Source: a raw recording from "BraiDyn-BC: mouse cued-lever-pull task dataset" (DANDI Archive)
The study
Water-restricted, head-fixed mice learned over 15 sessions to pull a lever with the right forelimb within 1 s of a tone and hold it for water. The collection was made to relate cortex-wide activity to movement and to behavioural change during learning.

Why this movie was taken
It samples training day 7 (65 of 116 trials rewarded that session) in awake female mouse VG1-GC#54, VGluT1-Cre::Ai162, 117 days old. GCaMP6s in excitatory neurons is imaged through the intact skull and reports population calcium, not single cells. Left panel: blue-excited fluorescence, fixed contrast. Right panel: blue minus violet dF/F against each pixel's 25th percentile in this clip, black -5.8% to white +31.8%; some blood-flow signal remains on vessels. Olfactory bulbs top, visual cortex bottom, left hemisphere left; the picture may be rotated or mirrored. It runs 0-59.4 s, 199 frames, about 0.3 s each (9 raw frames averaged), so faster changes are blurred. Spatial scale not recorded. Tone at 3.9 s, followed by a successful pull; water at 4.1 s. Longer pulling bouts at 4.1-8.1, 13.8-16.7, 17.7-19.9 and 21.9-24.2 s, with shorter pulls until 56.9 s; licks intermittently from 2.4 to 53.1 s.

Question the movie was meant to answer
Does activity across dorsal cortex change around the tone, water, lever pulls, licking and body movement, and if so where and when?

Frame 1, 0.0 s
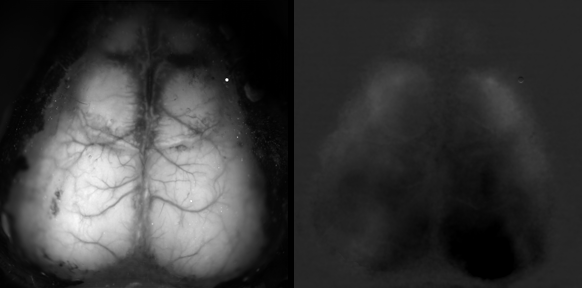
The dorsal cortex of an awake mouse is seen through intact skull: frontal and motor areas lie behind the olfactory bulbs, somatosensory cortex further back and to the sides, retrosplenial cortex along the midline and visual cortex at the rear. Excitatory neurons carry GCaMP6s, which brightens when spiking lets calcium in and decays over roughly a second, so each pixel pools many cell bodies, dendrites and axons. Dark vessels branch over both hemispheres because haemoglobin absorbs light; subtracting the violet signal removes much, not all, of the blood-volume effect.

A tone at 3.9 s should engage auditory input, and the pull, water and licking should recruit forelimb and orofacial sensorimotor circuits. On day 7, with 65 of 116 trials rewarded, this link is only partly learned.

Before the tone, and before any recorded lick, the cortex is mostly quiet but not uniform. Anterolateral frontal cortex sits modestly above baseline in both hemispheres, perhaps from small face or postural movements or ongoing activity. Posterior cortex is lower, and the right visual region falls well below its own 25th percentile. That could be a spontaneous trough in excitatory activity, though incompletely corrected blood flow could contribute; one frame cannot separate them.

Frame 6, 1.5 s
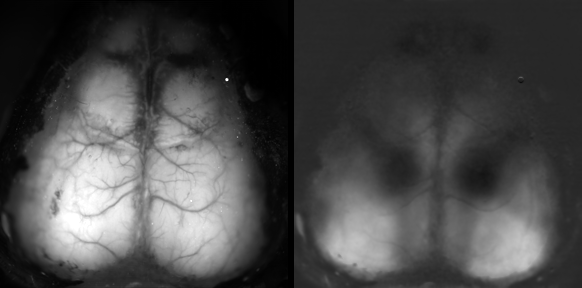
Visual cortex in both hemispheres switches into a strong, nearly synchronous burst of excitatory activity, more than two seconds before the tone and before the first recorded lick. A small left posterior patch rises first, near 0.6 s, while the right visual trough fills in. Both sides then climb steeply between about 1.2 and 1.5 s, as retrosplenial cortex and a medial strip of frontal cortex join more weakly. In other mouse work, visual, retrosplenial and cingulate/secondary motor areas are densely interconnected, so this probably reflects shared network or arousal drive. An eye movement or an unrecorded visual input could also start it.

The activity is selective: parietal-somatosensory patches on both sides, probably trunk and hindlimb territory, stay low, and anterolateral frontal activity fades. Such a large rise within a few tenths of a second favours neuronal calcium over slower blood flow, though it does not settle what caused the earlier trough.

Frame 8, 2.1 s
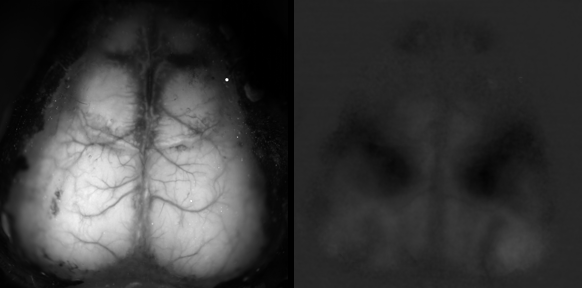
The visual burst ends almost as abruptly as it began. Most of the calcium signal is lost by 1.8 s, and by 2.1 s left visual cortex is near baseline while a modest residue persists in right posterolateral visual cortex. Retrosplenial and medial frontal cortex fade too. Excitatory firing was therefore probably a brief volley rather than a sustained state. The fall is fast for GCaMP6s, whose decay usually outlasts spiking, yet delayed blood volume does not explain it: the uncorrected fluorescence drops just as steeply, from about 19% to 7% in 0.3 s, while the implied blood-flow term barely moves.

Meanwhile the parietal-somatosensory troughs deepen and extend anterolaterally in both hemispheres, probably into limb and face territory. Their mirror symmetry and mismatch with the vessel pattern favour a real, coordinated drop in excitatory activity. Reduced thalamic drive or local inhibition could cause this, but inhibitory neurons are not labelled. The first recorded lick is still about 0.3 s away, so sensorimotor cortex shows no obvious preparatory rise yet.

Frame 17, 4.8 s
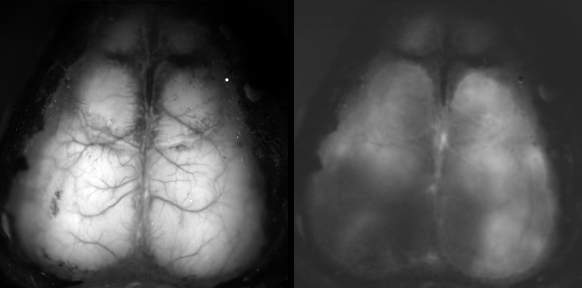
Sensorimotor cortex becomes broadly active after the tone, as the rewarded pull begins, but a smaller episode precedes it. Around the first recorded lick, the earlier limb/face trough begins to fill; by 3.0 s frontal-motor and anterior somatosensory cortex are active on both sides, along with right posterolateral visual cortex. This wave fades, and by 3.9 s both visual areas lie far below baseline.

Visual cortex largely recovers by 4.2 s while frontal and somatosensory areas rise again, reaching a strong, widespread response by 4.8 s that is larger in the right hemisphere. The speed favours excitatory activity over blood flow alone. Tone, forelimb movement, water and licking overlap too closely to assign causes. A right-limb pull should favour left motor cortex, so the opposite bias suggests orofacial, postural or arousal drive, unless the picture is mirrored.

The sharp midline streak at 2.4 and 4.8 s follows the sagittal sinus and its tributaries, so it is probably blood flow or slight brain motion, not retrosplenial firing.

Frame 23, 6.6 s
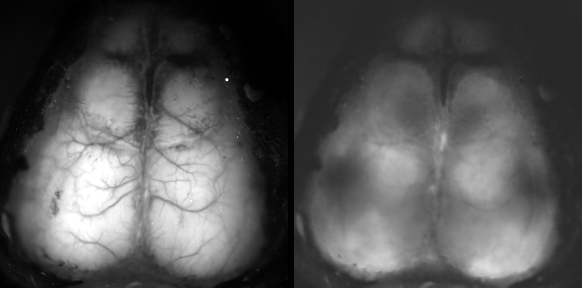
Cortical excitation narrows from the broad post-reward response to paired limb-somatosensory territories, then visual cortex joins again, all while the lever pull continues. The general wave, strongest on the right, peaks near 5.1 s and then fades frontally as the licking bout ends at 5.7 s. Both limb patches, probably forelimb and adjoining hindlimb somatosensory cortex, instead hold near 19-20% above baseline through 5.4-6.3 s, the left one sharper at its anterolateral edge. Touch and proprioceptive feedback from the right forelimb could drive the left patch, but equal strength on the right points to the other limbs or posture as well. Persistence beyond the roughly one-second calcium decay suggests continued firing.

Lateral somatosensory cortex, probably whisker territory, is low on the left and also dips on the right, so the response is not uniform arousal. Medial frontal cortex sags on both sides by 6.3 s.

Right visual cortex weakens by 6.0 s, then both visual areas rise over 6.3-6.6 s, erasing the earlier right bias. Self-motion, eye movement or arousal could drive this. The midline streak vanishes and returns independently of neighbouring cortex, supporting a vascular or motion origin.

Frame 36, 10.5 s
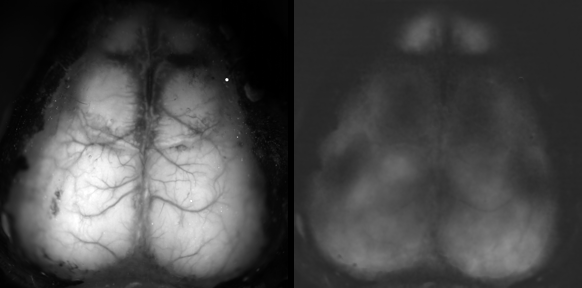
Limb-somatosensory cortex winds down as the pull ends while visual cortex stays strongly active on both sides. The left limb patch peaks at about 25% near 7.5 s against 18% on the right, as right-forelimb input should; part of that late peak is the correction for rising blood volume, since uncorrected fluorescence is nearly flat. After release at 8.1 s both patches fall, but they level off near 15% through a short recorded pull at 9.2-9.5 s and reach only 6-8% by 10.5 s. The second pull probably helps sustain them, which fits limb feedback.

Visual cortex follows a different schedule. It is active on both sides from 6.6 s, and from 8.7 s the right climbs to about 31% at 9.3 s while the left stays near 18%. The rise begins before the short pull and the lick at 9.5 s, so neither simply triggers it. The left catches up by 9.9 s, when the two are nearly equal, and both fade by 10.5 s. The bias is thus brief, perhaps from gaze or local dynamics on a shared drive. By 10.5 s frontal cortex is low.

Both olfactory bulbs brighten gradually from about 6 s, level off by 9 s and stay bright as cortex quiets. Mitral/tufted cells driven by sniffing or odour could explain this, but the slow rise also allows a blood-flow contribution.

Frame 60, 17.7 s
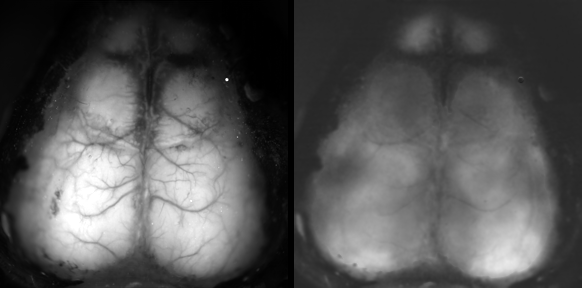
Limb-somatosensory cortex responds to two further pulls with no new tone or water listed, strengthening its link to movement rather than cue or reward. First, visual cortex fires a bilateral burst at 11.1 s while frontal and right limb cortex are low. Its occurrence in one of the stillest two-second periods on the load sensor argues against gross body movement as its cause.

A short pull with a lick at 11.7-12.0 s is then followed by a limb rise that peaks near 12.3 s, compact on the left and broader on the right, and fades to 2-5% by 13.5 s. This order fits sensory feedback. Both patches rise again when the long pull starts at 13.8 s and stay active through 16.5 s, while frontal-motor and anterolateral cortex rise from 13.8-14.1 s, suggesting wider sensorimotor recruitment.

Left lateral, probably whisker, cortex remains relatively low. Visual cortex barely joins at first: the left side is near baseline at 12.9-14.1 s. Both sides climb from about 16.5 s, past release at 16.7 s and through the licking that ends at 17.1 s, to 20-24% at 17.7 s as the next pull begins. Pulling alone therefore does not explain visual activity; arousal, gaze or body movement may. The olfactory bulbs dim near pull onset and later recover, perhaps with changed sniffing or blood flow.

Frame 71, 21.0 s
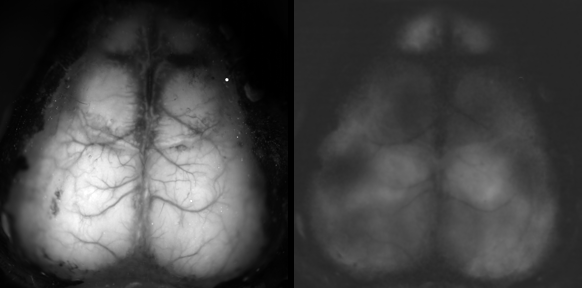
Visual cortex completes a bilateral burst, then excitatory activity retreats to the paired limb-somatosensory territories. Both visual areas peak near 18.3 s, just after the new pull begins. The right side falls first, the left stays high through 18.9 s, and both then decline over about two seconds, slower than after the 1.5 s volley, so firing probably tapered rather than stopped abruptly. The left burst ends sharply at its medial edge, with retrosplenial cortex much weaker, which fits a visual-area response better than a global blood-flow change. Its decline mid-pull again separates it from pulling itself.

The left limb patch is strongest around 18.3-19.2 s, during the pull. The right patch sharpens later and exceeds the left by 20.4-21.0 s, after release at 19.9 s. This weakens the earlier reading of these patches as mainly right-forelimb feedback: the left forelimb, hindlimbs or posture probably contribute. Frontal cortex fades and left whisker cortex remains low, while the bulbs stay bright, so the quieting is regional.

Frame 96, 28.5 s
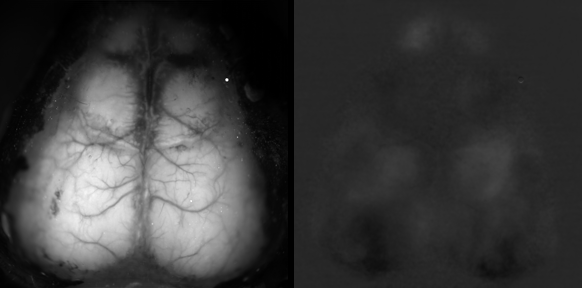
Limb-somatosensory cortex is only weakly active for most of the fourth long pull and then peaks as the lever is released. Both patches sit at about 4-8% from 21.9 to 23.7 s, well below the earlier long pulls, so holding the lever alone does not set their strength. They rise to about 11% at 24.3-24.6 s with face and frontal cortex, around licking at 23.9-24.2 s and release at 24.2 s, then nearly vanish by 26.1 s. Regrasping, posture or orofacial movement at the end of the pull probably adds drive.

Visual cortex shifts its bias: slightly right at 22.2 s, clearly left at 23.4 s, then strong on both sides at 24.6-25.2 s. Such switching suggests partly independent drive to each hemisphere, perhaps from gaze, on top of shared arousal. Visual activity outlasts the limb response, remaining clear at 26.1 s.

By 27.0 s left lateral, probably whisker, cortex and paired retrosplenial bands stand out. The bands precede the sharp midline streak of 27.3 s, so retrosplenial firing is likely. A brief recorded pull at 27.5 s then accompanies a shared wave through limb, face and visual cortex (7-9% at 27.6-27.9 s). By 28.5 s visual cortex has fallen below baseline and limb cortex keeps only the fading tail of that wave. The bulbs dim after about 25 s, with only a partial left-sided recovery.

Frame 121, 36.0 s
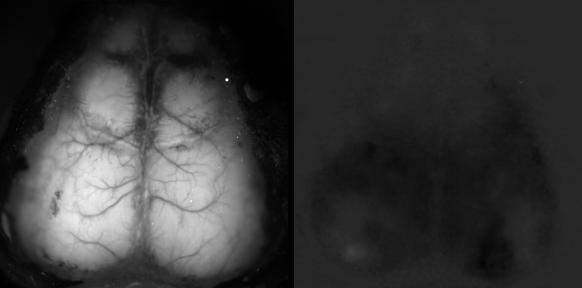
Excitatory cortex alternates between broad silences and modest shared waves that follow brief lever pulls, until visual cortex breaks away on its own. Limb and visual areas are low together from 29.1 to 30.3 s. Both limb-somatosensory territories and both visual cortices then rise to 4-7% at 30.9 s, just after a recorded pull at 30.7 s. Limb cortex is back below baseline at 32.1 s, with frontal and left face cortex slightly lower still, while posterior visual activity lingers. After another pull at 32.3 s a second limb and visual wave peaks at 33.0 s. A pull at 33.6 s produces no comparable rise, so the coupling is not fixed.

Visual cortex then fires alone: between 34.2 and 34.5 s both sides jump to about 10% and stay up to 35.4 s while the limb territories sink to about -3%. This repeats the 1.5 s volley's pattern of visual excitation with somatosensory suppression, so it probably reflects a recurring network state, perhaps tied to gaze or arousal, rather than the task. By 36.0 s it has collapsed to a small left visual focus amid a broad posterior trough, deepest in right visual cortex.

The bulbs are dim from 29.7 to 32.1 s, brighten to a peak near 33.3 s and fade by 34.5 s. Such quick reversals fit changing sniff-driven input better than the earlier slow rise did, but do not exclude blood flow.

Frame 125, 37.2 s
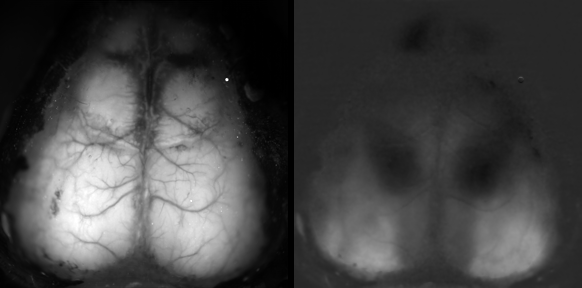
Visual cortex rebounds from a deep silence into another strong bilateral volley. At 36.3 s both visual areas drop further, deepest on the right. Lateral visual patches recover first at 36.6 s while the right medial part is still low, then both sides surge by 36.9 s and strengthen to 37.2 s. Since a right visual trough also preceded the 1.5 s volley, this may be a slow network alternation between low and high excitability, although gaze or arousal could set its timing. Such rapid deepening and reversal makes delayed blood volume a less likely sole cause of the trough.

A medial frontal strip rises by 36.9 s and retrosplenial cortex follows more weakly, resembling the network recruited at 1.5 s. The paired limb-somatosensory territories stay low, standing out mainly because their neighbours rise; they probably fail to join rather than being newly suppressed, though the right deepens slightly. The bulbs dim overall, most on the left, showing that the surge is regional.

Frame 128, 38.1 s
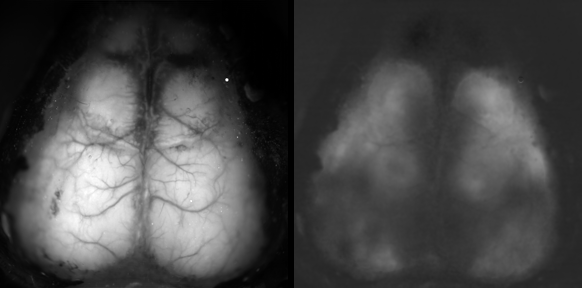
Cortical excitation flips from the visual network to frontal and sensorimotor cortex within about 0.3 s, as a recorded pull (37.4-38.4 s) and licking bout (37.4-38.1 s) begin together. At 37.5 s the limb troughs have largely filled and frontal and anterolateral areas have risen on both sides, while the visual volley has lost a quarter to a half of its strength and halves by 37.8 s. Frontal and face cortex keep climbing to 38.1 s, strongest in right frontal cortex and along both lateral margins, probably mouth and face territory. Licking and pulling together probably drive this, but their shared onset prevents separating them.

Limb-somatosensory cortex follows later and unevenly: a small right posteromedial focus, perhaps hindlimb or trunk, appears at 37.8 s and expands, while the left patch forms a ring around a dimmer core. That core lies in the former trough, so it may be recovering last or represent a body part not yet engaged.

Whisker and medial frontal cortex stay low, arguing against uniform arousal. The midline streak returns only at 37.5-37.8 s, near the switch, consistent with slight movement-linked brain motion.

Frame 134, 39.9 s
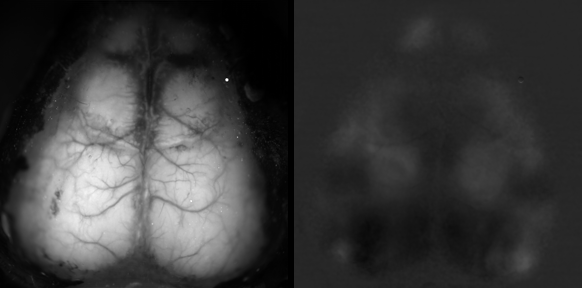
The sensorimotor wave runs about a second and then collapses, leaving visual cortex in another trough. Frontal, lateral face and limb territories hold near their 38.1 s level through 38.7 s, joined by a modest bilateral visual rise that was missing at the switch, so the two networks can be active together. Frontal and visual activity then fade, fastest after 39.3 s, while the paired limb-somatosensory patches decline last and remain faintly visible at 39.9 s. Since licking ended at 38.1 s and the pull at 38.4 s, limb cortex outlasts both; calcium decay, posture or paw replacement could sustain it after the general drive ends.

The left limb core nearly fills by 38.7-39.0 s, but the ring returns as activity wanes. Late recovery alone therefore no longer explains it; the core may represent a less engaged body part.

Medial visual and adjoining posterior cortex drop below baseline by 39.6 s, sparing small posterolateral visual foci on both sides, as in the recovery at 36.6 s. The bulbs reverse from dim to bright between 38.1 and 39.0 s, stronger on the left, then fade, perhaps with a bout of sniffing.

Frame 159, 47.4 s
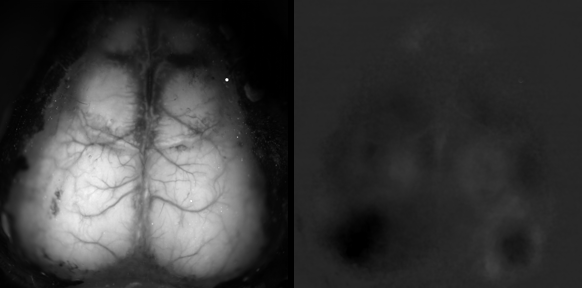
Visual cortex keeps cycling between silence and firing, and brief lever pulls recruit the limb territories in between. Posterolateral visual foci on both sides brighten alone at 40.5 s, then sink. A recorded pull at 42.3-42.8 s is followed by a wave that peaks at 42.9 s across limb (7-8%), frontal, face and visual cortex on both sides, fading by 43.5 s. Both visual areas then drop into deep troughs at 43.8-44.1 s. Because these follow the wave by about a second, delayed blood volume could contribute, but the troughs are just as clear in uncorrected fluorescence with little blood-flow change, so withdrawn excitatory drive remains likelier.

Lateral, probably whisker, cortex stays relatively high on both sides at 43.8 s, so silence is not cortex-wide. Limb cortex reaches its own minimum later, at 44.4 s. Right visual cortex recovers first, at 44.7 s; with a pull at 44.8 s the response spreads, peaking at 45.3 s in right visual cortex (11%) with limb cortex near 5%. Both visual areas are silent again by 46.2 s, when faint paired retrosplenial bands persist. Another pull at 46.4 s precedes a weak limb rise at 46.8 s.

By 47.4 s right visual cortex recovers around its margin, leaving a low core, while the left remains deeply low. Surrounding higher visual areas may reactivate before primary visual cortex. The weak limb patches are probably the tail of the last pull's response.

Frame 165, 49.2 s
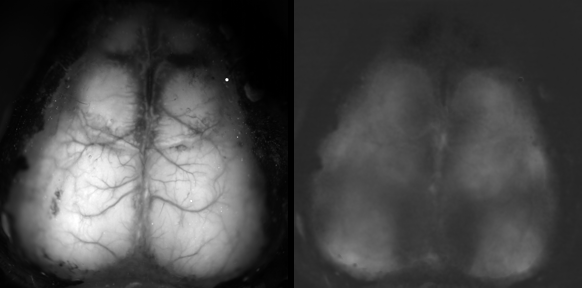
Most of dorsal cortex switches from patchy quiet to shared excitation within about 0.6 s, as a recorded pull begins at 48.9 s and licking at 49.0 s. Beforehand, both visual areas are still escaping their troughs: a medial band beside right visual cortex strengthens by 48.0 s, and the left margin recovers by 48.3-48.6 s, while both cores stay low. This persistent, now bilateral pattern strengthens the suggestion that medial higher visual areas recover before primary visual cortex, though area borders are not mapped here. Small paired frontal patches rise briefly near 48.3 s and fade, as right limb cortex dips.

At 48.9 s, activity rises broadly, with the left visual core lagging. By 49.2 s frontal, face, limb and visual territories are all active, while retrosplenial cortex stays weaker. Pulling, licking and arousal begin too close together to separate. The midline streak peaks at 48.9 s and is already fading as cortex strengthens, which fits brain motion at movement onset. The bulbs darken by 48.6 s and only partly recover, so they do not share the surge.

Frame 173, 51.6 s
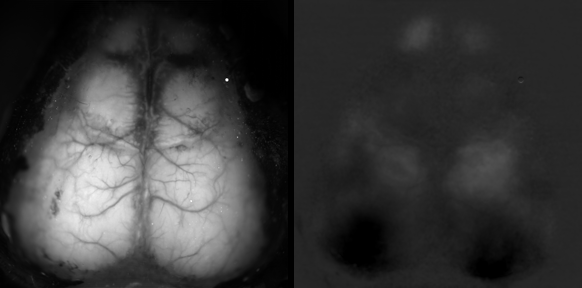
Limb-somatosensory cortex becomes the focus of the shared excitation, which then collapses and leaves visual cortex silent. Paired limb patches sharpen by 49.5 s and peak at 50.1-50.4 s, much stronger on the right (about 23% against 15%), while frontal and face areas stay moderately active. The peak comes 0.4-0.7 s after licking and the pull end at 49.6-49.7 s; slow calcium build-up or the return of the paws could account for the delay. The right bias suggests left-limb, hindlimb or postural input rather than right-forelimb pulling alone. The left patch's dim core re-emerges from 50.7 s as activity fades, consistent with a less strongly driven body part.

Right visual cortex strengthens by 50.4 s while a left visual core is already weakening at 50.7 s. Most cortex falls steeply by 51.3 s, and both visual cores are deeply low by 51.6 s, left leading. The more strongly activated limb cortex stays above baseline, so a blood-volume rise following local activity explains these troughs poorly; withdrawn excitatory drive is likelier.

The bulbs, darkest at 49.5 s, brighten by 50.7 s and outlast the cortical wave, so they follow the cortical surge with a delay.

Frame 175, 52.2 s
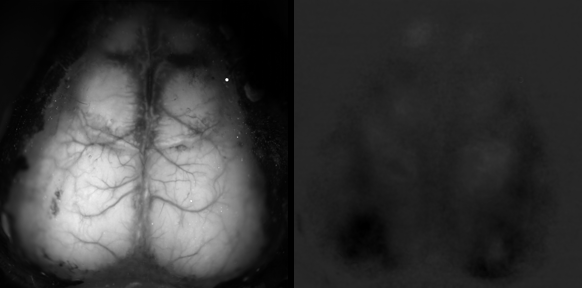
Visual cortex reaches its deepest silence and starts to escape within about 0.6 s, while the last limb-somatosensory excitation drains away. At 51.9 s the low regions have spread across most of both visual areas, the right catching up with the left. By 52.2 s both have shrunk sharply, leaving a compact left core and a patchier right one. Refilling this fast suggests that excitatory firing is resuming; clearance of excess blood volume would probably be slower.

A small focus inside the right trough brightens while its surroundings remain low. This weakens my suggestion that medial higher visual areas always lead recovery: excitability may return first in local patches whose position varies.

The left limb patch is almost gone and the right only faint, so the drive that favoured the right is ending. Lateral cortex, probably whisker territory, dips on both sides by 52.2 s as visual cortex recovers, so the two do not share one timing. The bulbs lose most of their signal by 51.9 s, ending their delayed response.

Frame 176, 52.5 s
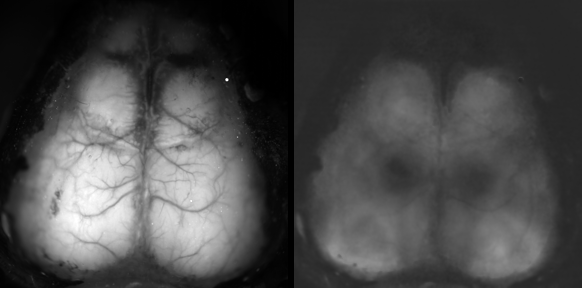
Excitatory cortex fires in a near-global volley within about 0.3 s, but limb-somatosensory cortex stays largely out of it. Frontal, lateral face/whisker and visual territories rise together on both sides, reversing the lateral dip and the visual silence. The paired limb territories remain as sharply bounded low islands, near or slightly above baseline, so they were probably not recruited rather than newly suppressed. At 49.2 s limb cortex joined the shared wave as a pull began; here no pull or lick is being recorded, so limb feedback should be small, and arousal, whisking or preparation for movement may dominate. Local inhibition or refractoriness after the recent limb activity could also hold limb cortex back.

Right visual cortex is strongest, including around the small focus that brightened first, so that focus may have seeded recovery. Left visual cortex lights at its margin while its formerly deepest core lags. Retrosplenial cortex joins about as strongly as frontal cortex, unlike the wave at 49.2 s, and the olfactory bulbs stay quiet, arguing against a global illumination change. The speed favours calcium over blood flow.

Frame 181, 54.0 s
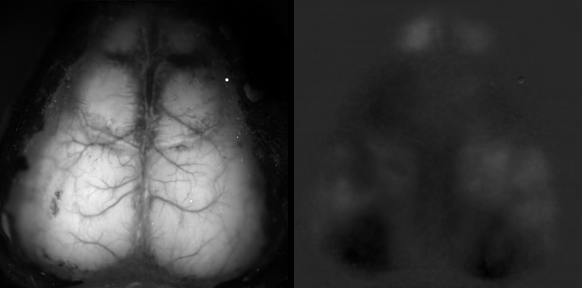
The global volley hands over to limb-somatosensory cortex and then collapses, repeating the 49-51.6 s sequence. The low limb islands fill from 52.8 s, right first, just before a brief pull and lick are recorded at 53.1 s; by 53.4 s the right limb territory is among the more active regions (9% against 5% on the left) while frontal cortex wanes. Limb cortex therefore joins the volley late. Limb feedback trailing an arousal or preparatory drive would fit this order, and the right bias returns. The left patch again forms a ring around its dim core.

Retrosplenial and frontal cortex fall by 53.7 s. Both visual areas then plunge below baseline by 54.0 s, the left more extensively, while right limb and lateral somatosensory activity lingers. The collapse follows that last recorded lick and pull, so loss of movement-linked drive may contribute, though visual cortex has repeatedly cycled without one clear trigger.

The bulbs brighten from 52.8 s, left more than right, and outlast the cortex, another delayed response consistent with sniffing or slower blood flow.

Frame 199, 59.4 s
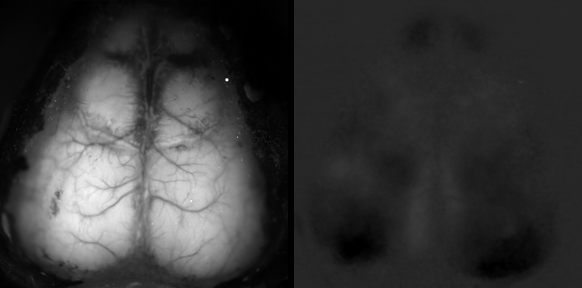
Excitatory cortex shuts down almost everywhere after the global volley, then restarts region by region while visual cortex stays mostly silent. At 54.9 s both hemispheres lie below baseline, in a stretch when the load sensor shows little body movement. Withdrawn arousal or movement drive could explain this, but so broad a dip could also include delayed, incompletely corrected blood volume.

Retrosplenial cortex leads, rising at 55.5-55.8 s as paired bands beside a darker midline, a pattern that favours neuronal firing over the vascular or motion streak. It precedes the last recorded pull, at 55.9-56.9 s. Limb-somatosensory cortex takes over from 56.1 s, grows through the pull and peaks at about 6% on the left and 9% on the right near 57.0 s, consistent with feedback from the limbs. Only a small right focus remains at 57.6 s.

After the pull, frontal-anterolateral cortex dips while medial and posterior parts of left visual cortex brighten at 57.9 s around a low core. Frontal cortex then rises modestly at 58.5 s without a listed lick or pull, so unrecorded face movement or ongoing activity is possible. By 59.4 s it has faded, weak retrosplenial bands remain and the bulbs are low. Low visual cores persist or recur despite limb activity, arguing against one shared movement drive.

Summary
Excitatory neurons across the dorsal cortex of this awake mouse fire in overlapping regional networks, reported by population GCaMP6s calcium. Visual cortex moved between deep silence and bilateral volleys; those at 1.5, 11.1, 34.5-35.4 and 37.2 s came with limb cortex low or falling, while those near 7-10, 18.3 and 24.9 s overlapped movement. Paired limb-somatosensory territories followed the lever: they were active in long pulls between 4.1 and 24.2 s and rose again after most short pulls, including those at 11.7, 27.5, 30.7, 32.3, 42.3, 44.8 and 55.9 s. Frontal, face and limb cortex rose broadly after the tone, peaking near 5.1 s frontally. Shared waves recurred at 42.9, 49.2 and 52.5 s; the last two narrowed toward limb cortex and collapsed. By 59.4 s visual cortex was silent again, with weak retrosplenial bands remaining.

Thalamic input, sensory feedback and arousal probably combine to recruit these networks through corticocortical connections. Inhibition may shape the troughs, but inhibitory neurons were not labelled. Visual bursts and troughs are equally clear in uncorrected fluorescence, so blood flow is not their main source; it may still distort slow changes, the midline signal and the bulbs.

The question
Yes for movement, only partly for the rest. Limb cortex averages 1-2% just before pull onset and about 7% at 0.6-0.9 s after it (17 pulls), and 14 of its 15 peaks fall within a pull or the next 1.5 s, against 68% expected by chance. Limb, frontal and face signals follow the load sensor across 2 s bins (r about 0.7-0.75), visual cortex less (r about 0.5-0.6). Limb cortex tracks movement similarly in two other recordings of this mouse (r 0.6-0.8). Visual cortex changes with movement but also fires in near-stillness (1.5 and 11.1 s). Licking almost always overlaps pulling; the one bout well apart from a pull (2.4-2.6 s) came with a frontal, face and limb wave. Tone, water, pull and licking overlap within a single trial, so their contributions cannot be separated. Many aligned trials with behavioural video are needed.

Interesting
1. Visual cortex fires while limb-somatosensory cortex is low (1.5, 34.5-35.4 and 37.2 s), and the balance flips at 37.5 s as pulling and licking start. In voltage imaging of other mice, arousal first depolarises primary visual cortex while hyperpolarising whisker somatosensory cortex [PMC5883328], so arousal or gaze shifts could contribute. The pattern is clear, the cause uncertain. Pupil, eye and body tracking, plus recordings in darkness, would test it.

2. Limb cortex joins some shared waves late and more strongly on the right (49.2-50.4 and 52.5-53.4 s), although a right-forelimb pull should favour the left. The left was larger near 7.5, 12.3 and 18.6 s and, on average after pulls, in two other recordings of this mouse, so a mirrored picture is an unlikely explanation; left-limb, hindlimb or postural feedback is likelier. Confidence is moderate for the timing and low for the source. Mapping body parts by touch and tracking all limbs would help.

3. The olfactory bulbs brighten on their own schedule, outlasting cortex at 10.5 s and lagging it at 50.7 and 52.8 s. Sniff-driven mitral/tufted activity is possible, but blood flow is a serious alternative, so confidence is low. Respiration recording with a calcium-insensitive fluorophore control would separate them.

